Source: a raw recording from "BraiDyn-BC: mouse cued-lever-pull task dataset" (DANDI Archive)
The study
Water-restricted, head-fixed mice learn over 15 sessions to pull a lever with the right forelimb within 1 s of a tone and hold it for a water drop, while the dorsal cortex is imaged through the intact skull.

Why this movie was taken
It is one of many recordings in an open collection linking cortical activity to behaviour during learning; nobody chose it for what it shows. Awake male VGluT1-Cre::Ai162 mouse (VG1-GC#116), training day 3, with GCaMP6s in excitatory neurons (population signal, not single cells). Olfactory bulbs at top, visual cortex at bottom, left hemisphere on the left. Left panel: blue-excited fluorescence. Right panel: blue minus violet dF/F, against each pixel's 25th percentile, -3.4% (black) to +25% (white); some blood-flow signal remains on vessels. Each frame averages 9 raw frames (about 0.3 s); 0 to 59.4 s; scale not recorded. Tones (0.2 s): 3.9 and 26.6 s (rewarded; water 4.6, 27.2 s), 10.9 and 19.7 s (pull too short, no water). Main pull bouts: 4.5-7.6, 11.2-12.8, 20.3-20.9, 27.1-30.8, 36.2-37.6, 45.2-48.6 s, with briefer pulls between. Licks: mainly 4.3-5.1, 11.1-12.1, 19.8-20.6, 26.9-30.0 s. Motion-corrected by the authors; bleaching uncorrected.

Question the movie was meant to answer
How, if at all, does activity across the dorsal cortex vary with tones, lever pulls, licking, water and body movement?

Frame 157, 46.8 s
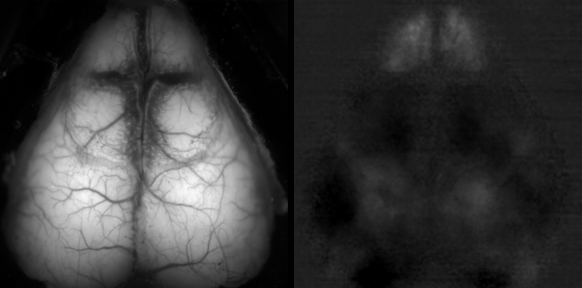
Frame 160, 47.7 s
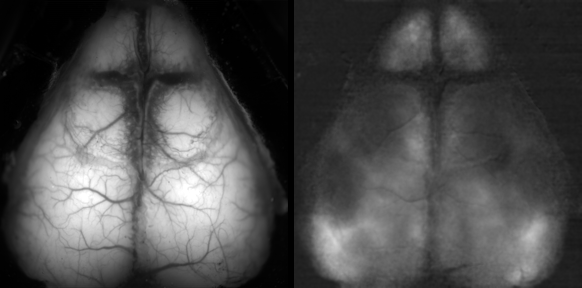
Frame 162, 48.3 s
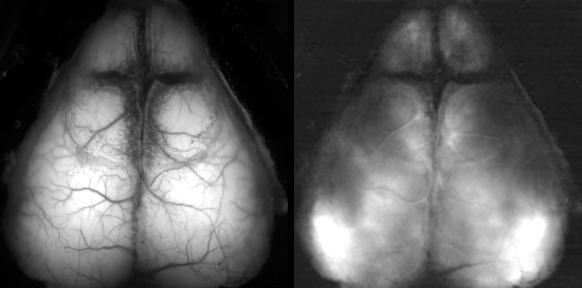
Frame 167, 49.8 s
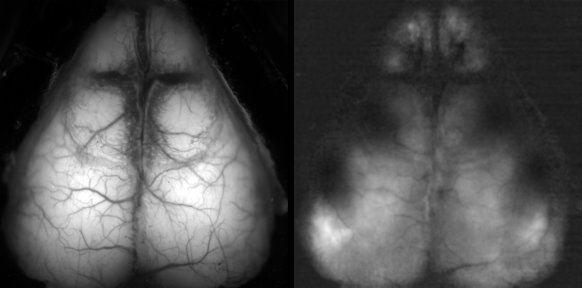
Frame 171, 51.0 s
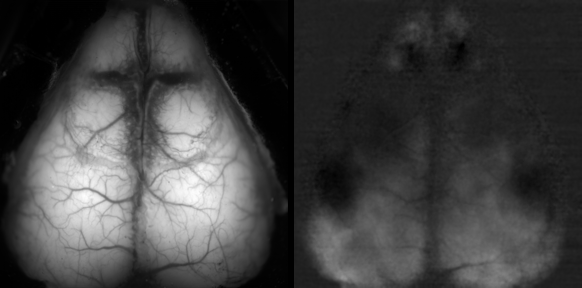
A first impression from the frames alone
Near-global surge that spares lateral frontal and anterior far-lateral cortex. From 47.4 to 48.3 s posterolateral cortex climbs to the display ceiling on both sides, with midline frontal and somatosensory cortex rising almost together. Lateral frontal and anterior far-lateral cortex stay low and then darken by 49.2-50.7 s. No tone, water or listed main lick bout coincides. Pial veins and the posterior sinus look mostly dark against bright tissue, unlike the bright sinus at pull onsets, so a simple venous surge fits poorly. The notes report strong movement, but the comparably strong movement at 4-6 s did not produce this map. Arousal, orienting, self-made sound or abnormal synchrony are inferences.

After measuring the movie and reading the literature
One strong surge across back of mouse cortex
Once in a one-minute film, with no tone, water or licking but with the mouse pulling a lever and moving, the outer back part of its cortex lit up strongly on both sides together with the midline; this is very probably real brain activity, but what set it off could not be tested.

This is one event, in one of six clips, and its trigger could not be tested. No pupil, face video, sound or EEG was available.

At 47.4 s, during a self-started lever pull with no tone, water or listed lick, this mouse's posterolateral cortex climbed on both sides from about baseline to at least 24.5% within 1.2 s. The next highest value there in the clip was 11.8%. Midline frontal and medial somatosensory cortex rose in the same 0.3 s frame.

The signal is very probably neural. Blue fluorescence alone shows the same rise. The inferred violet reference is about flat while the cortex brightens, then falls by 4.8% across posterior tissue 1.2 s after the peak, and less over veins. Activity followed by extra blood is the normal order (established knowledge). The same estimate picks up the bright sinus at other moments, so it can detect vessel signals. The image moved by at most 0.12 px. Against a clean reading, headplate edges brighten about 4% at the peak frame, so scattered light may add to the weaker areas.

The first reading needs trimming. Lateral frontal and far-lateral cortex were weak, not silent: they rose by 17-21% and 38-41% as much, then returned to baseline. The 3 s on screen is partly the correction; in blue alone the half-width is 1.5 s. Averaging and baseline choice cannot make this time course, but a one-minute excerpt can make an ordinary event look rare.

Is it just movement? Movement was present. Yet 27 other strong-load bins in six clips do not give this map (correlation at most 0.72), including 11 in this mouse (at most 0.65). Against the reading of an exceptional event, another mouse reached the same posterolateral strength (25.5%) within a near-whole-cortex rise beside a strong-load bin, and load and posterolateral signal do correlate in this mouse's other clips (0.55, 0.44). A weak look-alike occurs in the same clip at 24.3 s.

The nearest known result describes startle or twitch events as brief activation of broad sensory regions with blood changes following (PMC10592480). What is left as new is only the posterolateral emphasis, seen once. Epileptiform activity is unlikely: published events last under 0.2 s and recur often, and the dataset's authors report none. Sound or sight remains possible in principle, although the box was dark and sound-attenuated.

My conclusion: a real, strong cortical event, most probably a movement, startle or orienting response of a known kind. The archive's full-rate load, face and pupil records could decide it.

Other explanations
1. Blood flow or correction making the rise (about 3%). Against: blue alone rises, violet flat. For: the tail after about 48.6 s is enlarged by the correction, and blue itself is dimmed by the extra blood, so true duration is unknown between 1.5 and 3 s.

2. Motion, light or display (about 4%). Against: shift at most 0.12 px; cortex-shaped map; corner background of the corrected panel 0.0-0.2%. For: headplate edges brighten about 4% at frame 162, and violet over the veins jumps +1.6% in that frame only. Scattered light could explain part of the rise in lateral frontal and far-lateral cortex.

3. Epileptiform event (about 4%). Against: 1.2 s rise, 1.5-3 s width; published events are under 0.2 s, recur at 0.1-0.5 Hz and are typically absent from visual cortex; the dataset paper reports none. Not tested: no EEG.

4. Sound or visual drive (about 15%). For: hot spots lie anterolateral to the visual-cortex transient of 41.4 s. Against: dark, sound-attenuated box; tones in this mouse do not give the map. Not tested: no sound trace; auditory cortex could not be located.

5. Rebound after a pull (about 10%). Pull-offset alignment, event excluded: z 2.1 at +0.5 s, other clips 4.6 at +0.5 s and about 1, uncorrected for many lags. Against: onset precedes the end of the pull.

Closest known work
NEAREST: PMC10592480 (opened). Same: awake wide-field imaging in which startle or twitch events transiently activate broad sensory regions, visual cortex activates at locomotion onset, and blood changes follow. Differs: running mice, no lever; passages read do not describe a posterolateral maximum with weak lateral frontal cortex. Left as new: only that distribution, seen once.

PMC10120783 (opened): widespread activation at locomotion start; averaged walking, Thy1-GCaMP6f.

PMC11136495 (opened): cortical activity aligned to twitch, whisk, walk and pupil; two-photon cells; this map not found in passages read.

PMC5604087 (opened): epileptiform events in GCaMP6 lines; much briefer, recurrent, typically not in visual cortex.

PMC9671502 (opened): self-initiated lever pulls, wide-field; about pre-pull decoding.

PMC7142160 (not opened, abstract only): auditory to rostrolateral spread in a texture task.

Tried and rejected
Movement strength as sufficient cause: rejected at 2 s resolution, 27 of 27 other strong-load bins lack the map at 0.75 or above. 
Uniqueness of strength across mice: rejected, one other mouse matches it. 
'Veins spared' by the later violet fall: narrowed to 'fall less than tissue'. 
Locating auditory cortex from tones: failed, movement swamps the tone. 
Onset order: unresolved. 
Pull-offset alignment: inconsistent across three clips. 
Data handling: 9-frame averaging can merge sub-0.3 s steps but cannot create a 4 s event; the per-clip 25th-percentile baseline shifts values by a constant per pixel and cannot create the time course; a one-minute excerpt can make an ordinary event look unique, and this is not excluded. Violet is inferred from two 8-bit panels and invalid where clipped (left panel 42-61% saturated in the medial somatosensory boxes at frame 162).

